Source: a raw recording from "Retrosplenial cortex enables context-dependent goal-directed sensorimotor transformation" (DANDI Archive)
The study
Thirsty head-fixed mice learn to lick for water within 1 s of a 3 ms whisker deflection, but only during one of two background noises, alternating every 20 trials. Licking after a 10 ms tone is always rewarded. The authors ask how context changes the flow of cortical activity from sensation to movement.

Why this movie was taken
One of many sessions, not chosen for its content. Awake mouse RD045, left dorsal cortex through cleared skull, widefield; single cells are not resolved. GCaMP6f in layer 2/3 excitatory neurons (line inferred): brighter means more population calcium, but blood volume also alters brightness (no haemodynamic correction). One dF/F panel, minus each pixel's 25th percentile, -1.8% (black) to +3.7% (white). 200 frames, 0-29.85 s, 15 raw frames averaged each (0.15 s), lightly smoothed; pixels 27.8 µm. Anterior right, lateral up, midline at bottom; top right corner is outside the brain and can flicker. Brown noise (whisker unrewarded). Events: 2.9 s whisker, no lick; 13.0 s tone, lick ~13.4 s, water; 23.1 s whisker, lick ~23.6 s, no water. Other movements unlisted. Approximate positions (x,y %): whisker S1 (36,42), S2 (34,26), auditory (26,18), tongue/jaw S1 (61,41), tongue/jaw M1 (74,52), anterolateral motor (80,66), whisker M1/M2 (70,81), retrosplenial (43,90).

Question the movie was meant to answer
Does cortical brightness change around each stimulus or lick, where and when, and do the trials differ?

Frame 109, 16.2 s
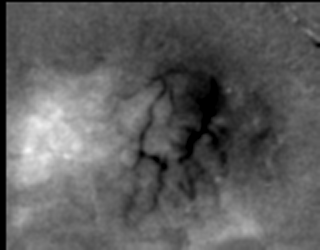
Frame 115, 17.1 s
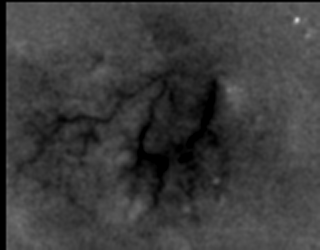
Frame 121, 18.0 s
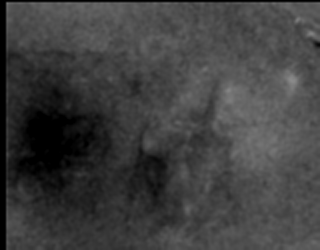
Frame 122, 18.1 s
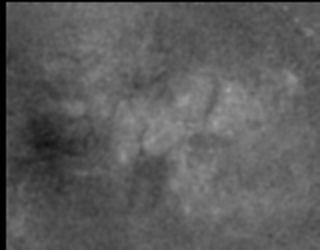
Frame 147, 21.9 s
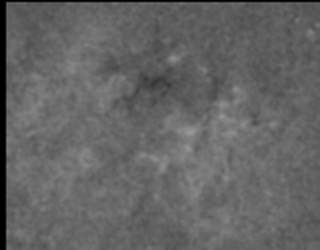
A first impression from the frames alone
The two licks leave different blood maps: lateral and anterior after the rewarded tone lick, medial after the unrewarded whisker lick. Frames: after the tone lick, the strongest darkening sits laterally around the tongue-jaw trunk at 15.3-16.2 s. A separate, weaker dark patch lies farther anterior, around tongue-jaw M1 and toward anterolateral motor cortex. After the unrewarded lick, the darkening at 25.2-25.5 s is centred on limb S1 and reaches medially, with no clear anterior patch. The earlier notes stressed the similarity of the two-tree pattern. Knowledge: haemoglobin absorbs GCaMP light, and inflow lags local activity by about 1 s. Inference: repeated licking or drinking after water may have engaged mouth cortex for longer, with the calcium signal partly cancelled by blood, so the blood map may separate consumption from a single failed lick. One trial of each type, and a second movement near 15.9-16.1 s, limit this.

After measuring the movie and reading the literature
Two licks' blood shadows differ, not clearly by reward
After two licks in one mouse, dark vessel-shaped shadows (probably blood) took different courses, but across eight licks the forward shadow appeared after 2 of 5 rewarded and 2 of 3 unrewarded licks and the central shadow after all eight, so its place does not tell whether the mouse got water.

The tests that would settle this could not be run: there are no lick counts, video, reflectance or many-trial averages here. What follows rests on eight licks (five rewarded, three unrewarded) in four mice, one of them a GFP mouse.

When these mice lick, cortex brightens and then dark, branching vessels appear, probably inflowing blood that absorbs the light (inference from shape and from similar shadows with GFP). The first reader saw the shadow laterally and anteriorly after a rewarded tone lick, but medially after an unrewarded whisker lick, and suggested that it marks drinking.

The contrast is present in the cited frames. At 1.4-2.0 s after the rewarded lick the lateral trunk and an anterior patch are dark (-0.86, -0.75%) while limb cortex is bright; at 2.0-2.6 s after the unrewarded lick limb and medial cortex are dark and the anterior patch is near zero. Displacement alone does not explain it.

It does not amount to two maps. Both trials darken laterally at 1.45 s, and both later darken limb and medial cortex, at 2.95 s after the rewarded and 1.60 s after the unrewarded lick. The anterior site started 0.8% brighter before the whisker stimulus; from its own baseline it fell further after the unrewarded lick (-1.20 against -0.95%), and its vessel is detectable in both trials.

Across all eight licks, anterior darkening below -0.5% followed 2 of 5 rewarded and 2 of 3 unrewarded licks. Limb and medial darkening followed all eight. The same mouse's other unrewarded lick gave the deepest anterior darkening, -2.45%.

Several measurements go against a simple dismissal. Anterior darkness lasted 3.00 s after the tone and 0.30 s after the whisker lick. The lag from lateral to limb darkening was 0.45 s or more in 3 of 5 rewarded and 0 of 3 unrewarded licks. My own proposed alternative also failed in part: lateral led limb in 5 of 8 with three ties, medial led lateral in two, and movement duration predicted neither darkness duration nor lag. Why the two trials differ in timing is therefore untested.

Processing contributes. Each pixel's 25th percentile sets zero, so unequal activity before the stimuli shifts the apparent maps. The black display limit clips the deepest troughs, so equal depth in limb cortex cannot be claimed and depth ratios are weak. Averaging to 0.15 s blurs lags near one frame. The excerpt supplies one trial of each type.

The nearest opened paper, PMC12119086, shows behaviour-linked, regionally uneven GFP changes from blood. The source passages read describe neither blood correction nor a post-lick blood map. What is left is a caution about baseline and timing in single-trial maps.

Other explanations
(a) Drinking prolongs mouth-cortex blood inflow: FOR, longer anterior darkness after the tone and longer lags in 3 of 5 rewarded licks; AGAINST, lateral darkness lasted 3.15, 1.95, 2.55, 0.90, 1.95 s rewarded against 1.65, 2.40, 1.20 s unrewarded, and anterior 3.00, 0, 0, 0.45, 0.90 against 0.30, 2.25, 0.60 s. About 12%.
(b) Reward outcome itself sets the map: no separation by place in 8 licks, but only 3 unrewarded. About 3%.
(c) Longer movement stretches the sequence: plausible in the main movie (proxy 2.40 against 1.20 s), not supported over 8 licks. About 10%, overlaps with (a).
(d) Displacement alone: contaminates frames 89-101; dark trees persist after it ends. Below 5%.
(e) True calcium fall as main cause: vessel shape and GFP argue against. Below 5%; continued calcium brightness can hide blood darkening between vessels, for example in limb cortex after the tone.

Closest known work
Nearest opened: PMC12119086 (passages). Same: GFP fluorescence changes with behaviour by haemodynamic occlusion, heterogeneous over regions; licking moves the brain. Differs: locomotion, gratings, mismatch; no lick outcome. Left as new: only a description of single-trial post-lick vessel shadows, with no reward rule.
PMC8802326 (opened, passages): facial and body movement dilates vessels in head-fixed mice; arterial responses shown for brief, moderate and long whisking. No lick-outcome contrast.
PMC6493772 (abstract only): reward size modulates monkey V1 haemodynamics; other species, area and timescale.
PMC8285666 (abstract only): calcium around delayed licking; no blood map.
PMC13313688 (source, passages): same data; analysis not found.

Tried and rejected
My own first reading, a fixed lateral-to-medial sequence stretched by movement: the order holds in only 5 of 8 (3 ties) and movement duration does not predict it. Displacement as sole cause: rejected for frames 103-115. Absence of the anterior vessel after the whisker lick: rejected with the other movie's template, registered within 1 pixel. Depth ratios: anterior/limb rewarded 0.47, 0.32, 0.12, 0.50, 0.93, unrewarded 0.43, 0.93, 0.22; lateral/limb rewarded 0.74, 0.66, 0.77, 1.08, 1.48, unrewarded 0.88, 1.08, 0.95: no separation, but clipping makes these weak. Could not be run: lick-count and video matching, 530 nm reflectance, averages over many trials, uncropped raw values. Searches found no direct match.

